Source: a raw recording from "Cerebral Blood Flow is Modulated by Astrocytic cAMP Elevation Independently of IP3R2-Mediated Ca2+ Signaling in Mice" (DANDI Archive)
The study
Astrocytes wrap the brain's blood vessels. The authors ask whether raising astrocyte cAMP changes vessel diameter, and whether this needs calcium release through the IP3 receptor IP3R2. bPAC, a bacterial enzyme that makes cAMP under blue light, is expressed in mouse cortical astrocytes by AAV.

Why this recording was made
It is one of many, with control mice and IP3R2 knockouts as comparisons; it was not chosen for what it shows. Awake female bPAC mouse, 12 weeks. The file lists an Itpr2 mutant strain, but whether this animal is a knockout is not stated. Somatosensory cortex from above, one-photon macroscope. Albumin-mScarlet labels plasma, so surface vessels are bright. Left: fluorescence. Right: smoothed change from the first 14 s, -5% (black) to +5% (white), mid-grey none. Bright lines on both walls mean widening, dark lines narrowing, one of each movement; slow, even brightening of all vessels can be background bleaching. Blue light 14.2-15.2 s; dimming of all vessels during it is light leak. Excerpt 0-89.4 s, 150 frames, 3 raw frames averaged in each (0.6 s per frame). Small sideways shifts corrected, broad brightness changes divided out. Scale not recorded.

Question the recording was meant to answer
Does vessel diameter change after the blue-light pulse, and if so in which vessels, which direction and when?

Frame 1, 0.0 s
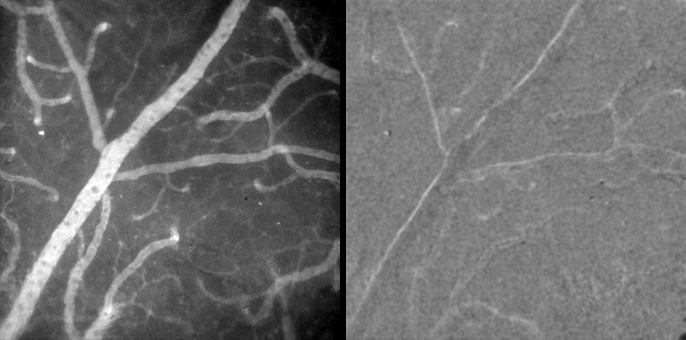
The blood vessels on the surface of an awake mouse's somatosensory cortex are being filmed through their plasma, which albumin-mScarlet labels. A wide trunk, probably a vein given its calibre and converging tributaries, crosses a network of narrower vessels. Several of these end abruptly in bright tips, probably where they dive into or rise from the cortex; arterioles and venules cannot be assigned with certainty from one frame.

In cortex generally, arteriolar smooth muscle sets tone and actively changes diameter, while veins mostly follow pressure passively. Astrocytes, unseen here, wrap these vessels with endfeet and can release signals that relax or constrict the muscle. Blue light at 14.2 s will drive bPAC to make cAMP inside astrocytes, testing whether this alters diameter. Whether this mouse has IP3R2 is not stated.

Before any stimulation, the trunk and its two main branches are already slightly full. Relative to the 14 s baseline average, the vessel meeting the trunk from above and the side branch opposite are about 4 to 5% wider and the trunk about 2%, while neighbouring vessels differ by about 1% or less. The bright lines lie mostly along one wall because a slight sideways shift of the brain adds to the widening. Widening confined to vessels that join one another suggests a venous tree holding more blood.

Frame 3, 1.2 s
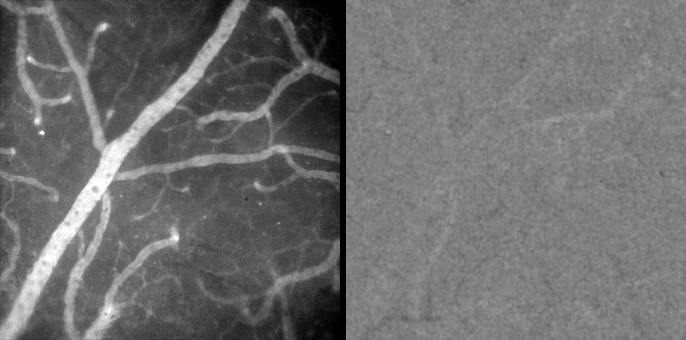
The trunk and its two branches empty back to their baseline diameters within about a second. The vessel from above goes from about 5% wide to 2% at 0.6 s and to baseline by 1.2 s, with the side branch and trunk in step. Other surface vessels, which had not widened, do not narrow. A brain shift would move every vessel and leave calibre unchanged, so this is a small real loss of volume in one connected set of vessels, probably venous. Both its speed and its limitation to that set fit a change of venous pressure, for instance as the animal moves or relaxes, better than a change in arteriolar tone; the animal's behaviour is not recorded.

What remains is a faint brightening within the vessel alongside the lower trunk and the one beside its upper half, about 3% in each lumen. Neither gains paired wall lines, so this is not evidence of widening; a change in the plasma and red-cell mix or in focus could explain it. bPAC has not yet been activated by light, so swings of this size belong to the resting state.

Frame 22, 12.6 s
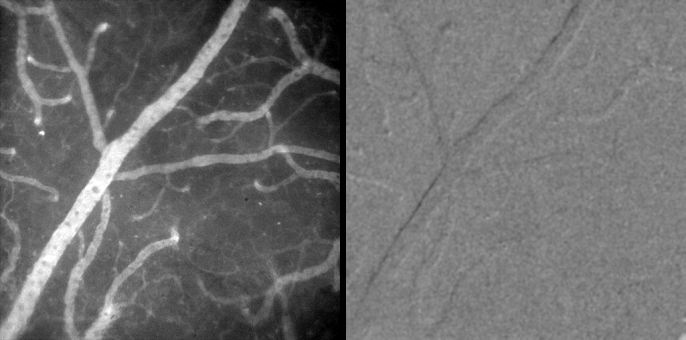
The trunk and its two branches keep swelling and shrinking slightly together before any light, with no sustained change. The vessel from above is about 3% narrow at 5.4 s, 3% wide at 8.4 s, 2.5% narrow at 10.2 s and again below baseline at 12.6 s; the side branch follows with about 2%, and the trunk with less than 1%. Other surface vessels do not share the rhythm. The brain also drifts slowly sideways, so the trunk's opposite walls often differ, bright on one side at 3.0 s and dark on that side by 12.6 s.

Because the vessels that join the trunk change together, venous filling and emptying is the likeliest source, though its driver (breathing effort, posture or upstream flow) is not recorded.

The vessel beside the trunk's upper half brightens through its lumen at 1.8 to 2.4 s, by about 6%, then fades, without widening; plasma-richer blood or focus could do this. bPAC has not yet been driven, so a convincing response must exceed these fluctuations and persist.

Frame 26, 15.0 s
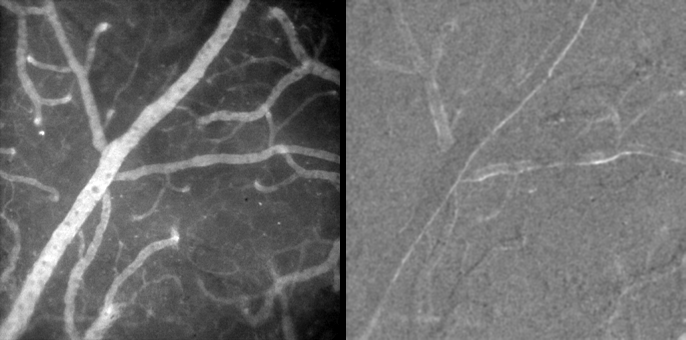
The trunk and its two branches begin to widen together, but they start before the blue light, so bPAC cannot have triggered the onset. At 13.2 s the vessel from above and the side branch are both about 2% wider than baseline and at 13.8 s about 4%, with faint lines on both walls. By 15.0 s the side branch reaches 6 to 7%, the vessel from above about 4% and the trunk nearly 2%. The trunk's bright line lies along one wall only because slow brain drift is added to its widening; its dimming at 14.4 s is light leak.

The two narrower vessels join the trunk and widen with it, so they are most simply tributaries filling along with their vein. Around running bouts in awake mice, pial arteries dilate quickly by about 20% and veins more slowly by about 7% (PMC4181491). Here no vessel outside this set widens comparably, so a rise in venous pressure or volume fits better than arteriolar relaxation. Astrocytic cAMP should now be rising, but any effect must be separated from a change already under way.

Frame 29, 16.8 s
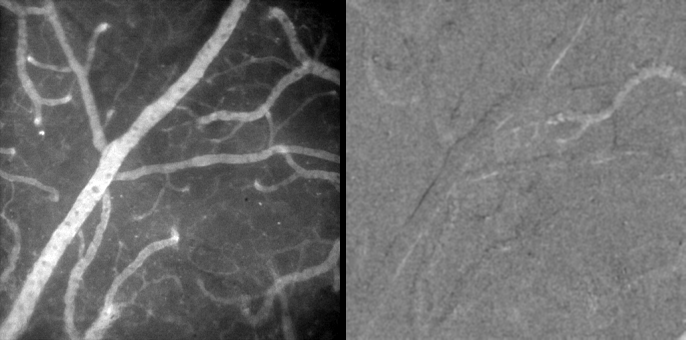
The early widening grows a little more after the light comes on, then collapses. The vessel from above peaks about 6% wide and the side branch about 7% at 15.6 s, and the trunk at about 2%, along both walls in its upper stretch. All three are back at baseline by 16.8 s. Because the rise began before the light, the extra step at 15.0 to 15.6 s may be its continuation, or a reaction of the awake animal to the flash; it is too brief to be a sustained cAMP-driven dilation. Widening of both walls in a vein and its tributaries at once is a real change of calibre, which sideways movement of the brain does not produce.

A separate vessel beside the trunk's upper half, with its fine side branches, brightens from 16.2 s, its lumen gaining about 7% by 16.8 s. A vessel on the far side of the trunk brightens by about 5% at the same time. Neither shows clear widening, so plasma-richer blood reaching both, or a brief focus change, is likelier. bPAC has probably raised astrocytic cAMP by now, but no vascular response can yet be attributed to it.

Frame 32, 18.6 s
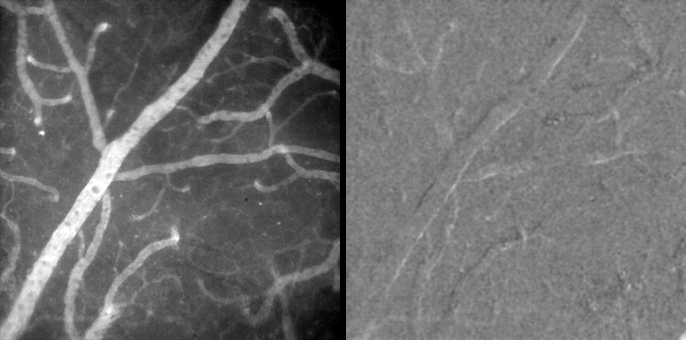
The vessel beside the trunk's upper half loses its brightening: its lumen is almost at baseline by 17.4 s and about 3% below it at 18.0 s. The branching vessel on the far side of the trunk rises and falls with it, so the cause is shared by vessels that do not visibly connect. A brief change in the plasma-to-red-cell mix arriving through a common feeding tree is probable, since red cells exclude labelled albumin; a focus change is also possible. Neither vessel clearly changes calibre.

The trunk's two branches meanwhile keep swinging: the vessel from above is about 2% narrow at 17.4 s and 2% wide at 18.6 s, the side branch also reaches 2%, and the trunk's lower part about 1%. A slow brain drift is superimposed, which is why the trunk shows one dark and one bright wall. These swings are no larger than those before the light.

More than three seconds after the pulse, astrocytic cAMP has probably risen, yet no vessel shows sustained widening or narrowing.

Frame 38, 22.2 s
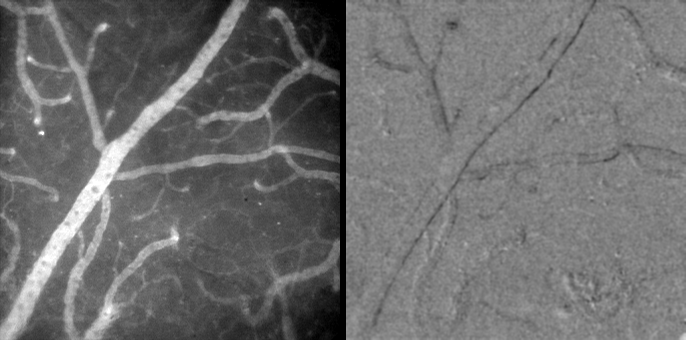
The trunk and its two branches narrow together about five to eight seconds after the pulse. From about 2% wide at 19.2 s, the vessel from above and the side branch fall to about 3% below baseline at 21.6 s and 4 to 5% below at 22.2 s, the trunk to about 2 to 3% below. By 22.2 s the side branch has dark lines along parts of both walls. The trunk's dark line switches sides at that moment because the sideways correction steps, not because the vessel does anything.

This is the deepest narrowing so far and follows the widening around the pulse, so an undershoot is possible, as is constriction triggered by astrocytic cAMP. Yet it is the same vein-like set that swelled and shrank before the light, and the vessels beside it hold their calibre. A vein and tributaries losing volume as inflow or venous pressure falls therefore fits better, though this is a guess. The vessel beside the lower trunk stays at its resting width. The narrowing must persist before it counts as a response.

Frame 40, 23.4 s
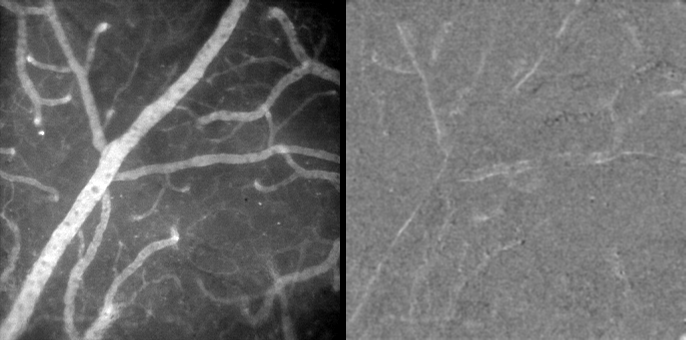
The narrowing reverses at once, so it was not the start of a held cAMP-driven constriction. The vessel from above and the side branch recover to about 1% below baseline at 22.8 s and are 3 to 4% wide at 23.4 s, while the trunk returns to baseline or just above. The side branch is bright along parts of both walls; the other lines look one-sided because of the remaining offset of the brain.

A swing of some 8% in calibre within 1.2 s, in several connected vessels together, is fast for a change in smooth-muscle tone; slow vasomotion in cortex generally cycles over about ten seconds. Movement is not a sufficient explanation either, because neighbouring vessels in the same field do not change. Passive refilling of a compliant venous tree is the likelier cause, and a similar swing occurred around the pulse.

The fine speckle along the vessel beside the trunk's upper half is fixed in place and strengthens gradually as the brain drifts, so it does not report changes in blood. Nine seconds after the pulse, no sustained diameter response is established.

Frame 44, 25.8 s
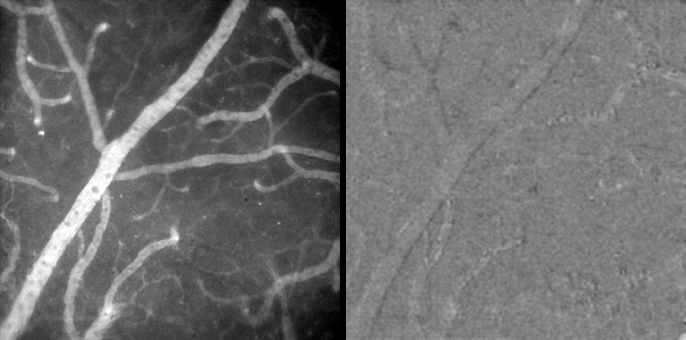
The trunk and its two branches lose the widening noted at 23.4 s and slip below baseline. The vessel from above and the side branch are both about 4% wide at 24.0 s, 1.5 to 2.5% at 24.6 to 25.2 s or less, and about 1% narrow by 25.8 s; the trunk follows from about 1% wide to about 1% narrow. This is another fluctuation of a few seconds, as before the pulse, and not a held response to astrocytic cAMP.

The brain's slight sideways offset keeps the trunk's walls unequal, so a single bright or dark wall here says little alone; the summed change of both walls shows a real, small fall in calibre. The trunk's lumen also brightens faintly and evenly as it narrows, which points to plasma content or focus.

The vessel beside the trunk's upper half brightens by about 3% through its lumen between 24.0 and 25.8 s without widening, as a changing plasma-to-red-cell mix or focus would produce.

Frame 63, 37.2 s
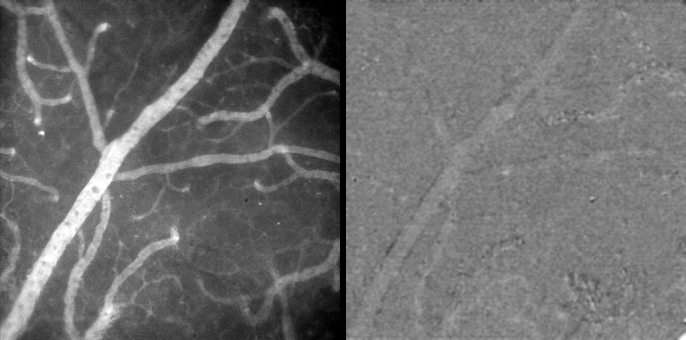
The trunk and its two branches narrow repeatedly and stay on average about 1% below baseline through this stretch. The vessel from above and the side branch dip about 4% at 26.4 s, recover by 27.6 s, dip about 4% again at 31.8 to 32.4 s and 2 to 3% at 34.2 s. The trunk falls by 1 to 2% each time and is still about 1% narrow at 37.2 s. Slow brain drift makes the dark line stronger on one wall, but the calibre loss is present in the sum of both walls.

By 37.2 s the trunk's lumen also brightens evenly by about 2% within 0.6 s, too fast for bleaching; focus or plasma content is likelier.

The narrowing involves the vein-like trunk together with its tributaries, and each dip reverses within about a second or two, so passive loss of venous volume fits best. The possible arterioles nearby hold their calibre to within about 2%. A link to astrocytic cAMP remains unproven: the dips resemble those before the pulse, although they reach slightly deeper.

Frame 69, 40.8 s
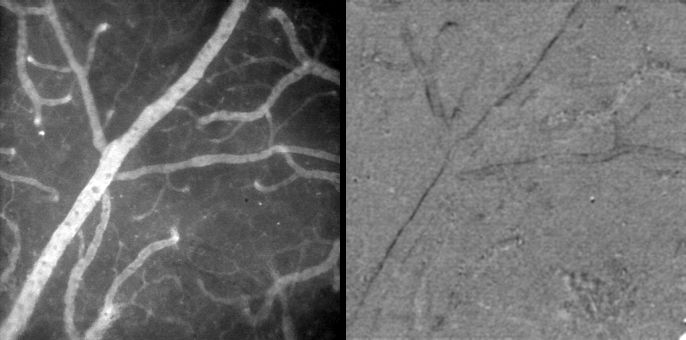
The trunk and its two branches narrow together about 24 to 26 s after the pulse, in two steps. Calibre falls by 3 to 3.5% in the vessel from above and 2 to 3% in the side branch at 38.4 to 39.0 s, nearly recovers at 39.6 s, then falls to about 4% and 4.5% at 40.8 s, with the trunk about 2% narrow. By then the side branch and the vessel from above are dark along parts of both walls. The trunk is dark mainly along one wall because slow brain drift is added to its narrowing.

The trunk's even lumen brightening fades. The vessel beside its upper half brightens through its lumen by about 6% at 39.0 s and only partly fades, without widening, probably from plasma content.

Narrowing shared by the trunk and the vessels joining it fits a venous tree passively losing volume. The depth matches the dip at 22.2 s and is only moderately larger than those before the pulse. An astrocytic cAMP effect is possible, but the narrowing must persist.

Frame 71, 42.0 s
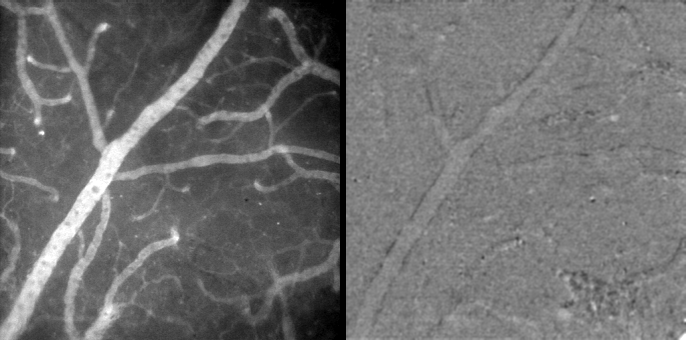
The joint narrowing holds for about a second and then starts to lift, so it is not a held constriction. The vessel from above and the side branch are still about 4% narrow at 41.4 s, when the trunk reaches about 2.4% below baseline, its narrowest so far or close to it. By 42.0 s the branches are only 2% narrow and the trunk about 1.7%. Branches and trunk move in step while neighbouring vessels hold their calibre, so this supports a venous tree losing and regaining volume, and movement of the brain cannot account for it.

The trunk keeps faint dark edges along stretches of both walls while its lumen brightens evenly from 41.4 s. A vein losing calibre should hold a thinner layer of plasma and, if anything, dim, so plasma-richer blood or slightly sharper focus probably accounts for the lumen. The vessel beside its upper half loses its brightening, again suggesting varying plasma content.

Nearly 27 s after the pulse, no sustained response to astrocytic cAMP is established.

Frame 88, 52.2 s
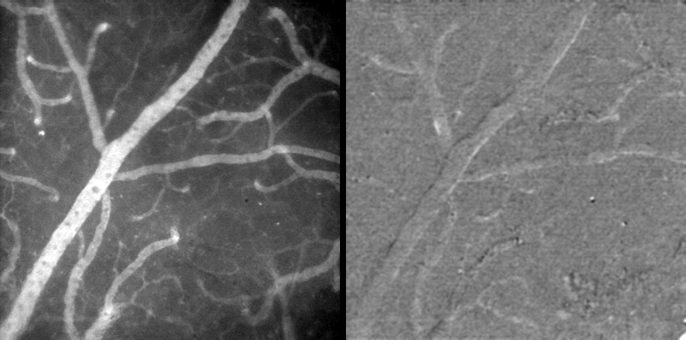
The trunk and its branches slowly refill from the narrowing at 41 s, passing baseline 31 to 38 s after the pulse. At 43.8 s the trunk is still about 1.6% and the side branch 2.5% narrow. By 45.6 s the side branch and the vessel from above are about 1% wide. The side branch's far end, beyond its bend, goes from narrow to 2 to 4% wide at 45.0 s and holds most of that through 52.2 s, outlasting earlier fluctuations of a few seconds. The vessel from above reaches nearly 4% at 52.2 s, but the trunk only returns to baseline.

The trunk's one bright and one dark wall come from a slow brain drift that has been building for some 25 s, not from a shift at one moment.

Several fine vessels brighten through their lumens, as slow background bleaching or plasma-richer blood would produce; the bright patch in the vessel from above near its junction, clear at 52.2 s, may be a local plasma-rich stream. The far side branch's modest, held widening is the best candidate yet for a delayed effect of astrocytic cAMP, but its parent vein does not share it, and venous refilling is simpler.

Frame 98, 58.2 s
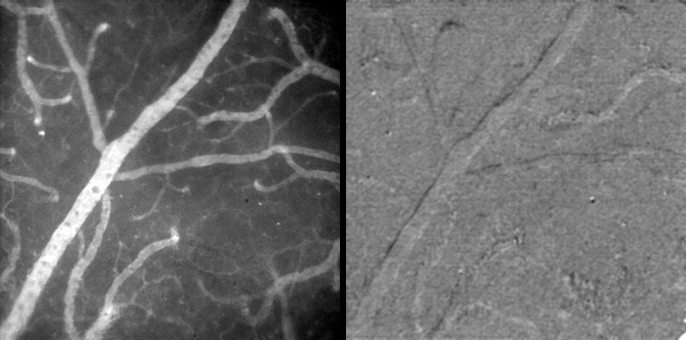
The slow widening does not hold, so it was not a sustained response to astrocytic cAMP. The vessel from above falls from 3.5% wide at 52.8 s to 2% narrow at 55.2 s, is 4% wide again at 56.4 s and 3.5% narrow at 58.2 s, 43 s after the pulse. The side branch swings in step, from about 3% narrow to 2% wide to 4% narrow; its far end also loses its widening by 54.0 s. The trunk follows with about 1% either way.

The trunk keeps one wall dark and the other brighter throughout because the brain's slow drift continues, but the calibre swings ride on top and alter both walls. Nearby vessels outside this set do not share them, which movement would require. Connected veins filling and emptying passively as venous pressure changes is the likelier cause, and reversal within 1.2 to 1.8 s is fast for smooth-muscle control.

The patch near the junction fades by 55.2 s, fitting a passing plasma-rich stream. The vessel beside the trunk's upper half brightens through its lumen by 58.2 s, probably from plasma content, without a clear change in width.

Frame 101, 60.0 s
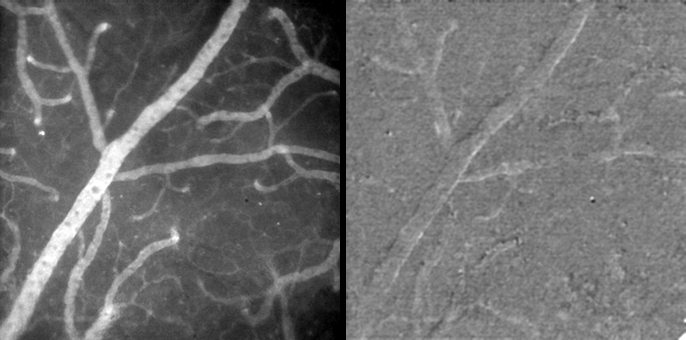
The connected trunk, side branch and vessel from above swing again from narrowing to slight widening, now 45 s after the pulse. The two branches are still about 3.5% narrow at 58.8 s, 1% narrow at 59.4 s, and by 60.0 s the vessel from above is about 3% wide and the side branch nearly 2%. The lower trunk goes from about 1% narrow to 1% wide. The vessel from above and its offshoots brighten through their lumens as they swell, as a thicker column of labelled plasma would. Brain drift makes the trunk's bright wall sharper on one side.

Swings repeating every few seconds, each reversing in about a second and confined to one set of joined vessels, fit passive venous filling and emptying better than smooth muscle driven by astrocytic cAMP.

The vessel beside the trunk's upper half dims as the others brighten, and did so around some earlier swings. It may therefore belong to a separate, possibly arterial, tree, but the opposition is loose and its own calibre hardly changes, so varying plasma content remains the simplest reading.

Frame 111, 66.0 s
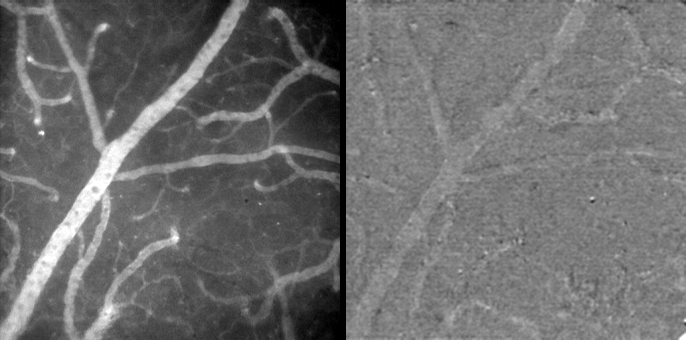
The trunk and its branches stay slightly full and peak about 50 s after the pulse, then empty. The vessel from above holds about 2 to 2.5% above baseline from 60.6 to 62.4 s, reaches 4 to 5% at 64.2 to 64.8 s and is back at baseline by 66.0 s. The trunk reaches about 1 to 1.5% and the side branch 1.5% at 64.2 s, the side branch then falling about 1.5% below baseline. The trunk's bright and dark walls vanish abruptly at 63.0 s because the sideways correction steps; the brain's slow drift does not reverse. What remains on both walls at 64.2 s is a small true widening.

Rise and fall within about two seconds in joined vessels again fits passive filling, and no sustained response to astrocytic cAMP emerges.

The trunk's even lumen brightening remains, consistent with bleaching or plasma content. The vessel beside its upper half brightens again by 66.0 s as the side branch narrows, without widening itself, as varying plasma content would produce.

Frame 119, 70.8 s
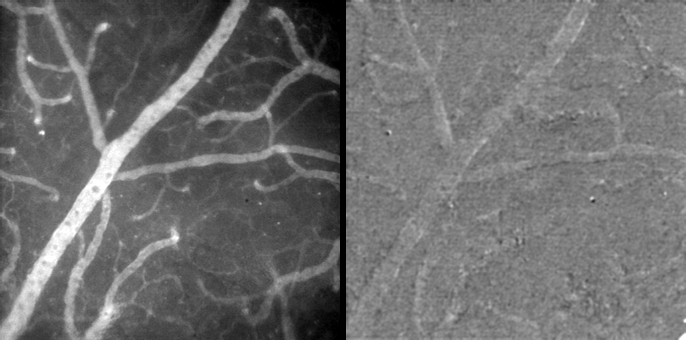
The connected vessels hover near baseline, with only small and uneven changes about 52 to 56 s after the pulse. The vessel from above rises from about 1% narrow at 66.6 s to 2% wide at 68.4 s and again at 70.8 s, dipping to baseline between. The side branch recovers from about 3% narrow at 66.6 s but does not exceed baseline, so its brighter lumen at 70.8 s is not widening. The trunk stays within 1% of baseline. One bright and one dark edge on the side branch from 69.0 to 70.8 s come from a step in the sideways correction and not from a vessel change.

Part of the trunk's lumen brightening drops away between 66.6 and 67.8 s, so that part cannot be bleaching; plasma content or focus fits better, over a slow rise that bleaching may cause. A bright patch recurs in the vessel from above near its junction at 67.8 to 68.4 s, probably plasma-rich blood.

The vessel beside the trunk's upper half also shows one dark edge from the same step, which is not evidence of an opposite response. No sustained cAMP response is established.

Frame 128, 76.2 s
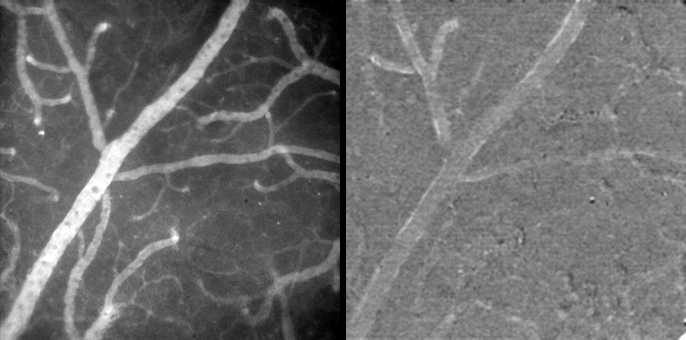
The vessel from above is now wider than at any earlier time, about 61 s after the pulse, and its trunk is beginning to follow. It holds about 2% above baseline from 72.0 to 74.4 s, then climbs to 4 to 5% by 75.6 s and 7% at 76.2 s, with bright lines along both walls and brightening offshoots. The trunk, whose lumen had brightened without much widening, reaches about 1 to 1.5%, less than around the light pulse. The side branch stays within 1% of baseline, so this swelling is centred on the vessel from above.

The rise builds over two to three seconds along one tributary and its offshoots, while the possibly arterial vessel beside the trunk's upper half stays near baseline. Passive filling of a venous branch therefore fits better than arteriolar relaxation. Widening of both walls without blurring of other vessels argues against movement in depth. Earlier episodes reversed within seconds, so this one must last before it suggests a delayed effect of astrocytic cAMP.

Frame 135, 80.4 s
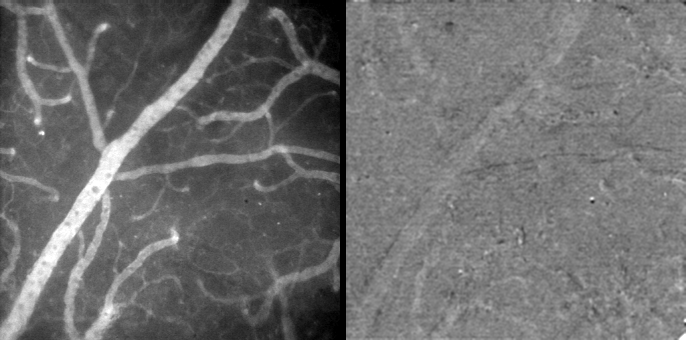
The vessel from above and its offshoots reach the largest widening of the movie so far, then lose it, so it was a transient and not a lasting response to astrocytic cAMP. From 76.8 to 78.6 s, about 62 to 64 s after the pulse, that vessel is about 11% wide along both walls, and its offshoots also swell. The trunk widens only about 2%, much as it did around the pulse. The side branch hardly joins in, reaching 2% at 76.8 s, and then narrows to about 4% below baseline at 80.4 s, when its edges turn dark.

The widening falls to 7% at 79.2 s and is gone by 80.4 s. It moves both walls outward, brightens the lumen as a thicker plasma column should, and spares other vessels, so neither sideways shift nor movement in depth explains it. A rise and fall over about five seconds fits one venous branch passively filling and draining, perhaps as venous pressure or inflow changed with the animal's behaviour; the delayed fall in the side branch suggests that branches of the tree do not always fill together.

The fine link between the side branch and the vessel beside the trunk's upper half also brightened at 76.8 s, weakening the idea that the latter is a wholly separate arterial tree.

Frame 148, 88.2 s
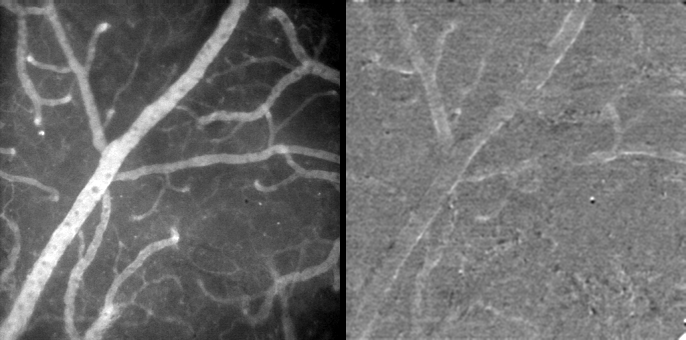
The trunk, the vessel from above and the side branch swell again at about 73 s after the pulse, in another swing like the earlier ones and not a continuation of the widening lost at 80.4 s. After a small rise of about 1 to 2% in the trunk and the vessel from above at 81.6 s, calibre settles near baseline from 83.4 to 87.6 s, with the side branch 1 to 2% narrow for most of that time. The trunk's even lumen brightening at 82.8 to 84.0 s fades by 85.8 s without a width change.

Between 87.6 and 88.2 s the vessel from above jumps to about 5% wide, the side branch to 3% and the trunk to just over 1%. The trunk's sharper line along one wall reflects the brain's residual offset added to this widening. Onset within 0.6 s, in joined vessels together, points to passive venous filling and is too quick for a slow cAMP-driven relaxation.

The vessel beside the trunk's upper half brightens by about 6% through its lumen at 84.6 s without widening, again probably from plasma content. With the excerpt nearly over, no sustained diameter response is established.

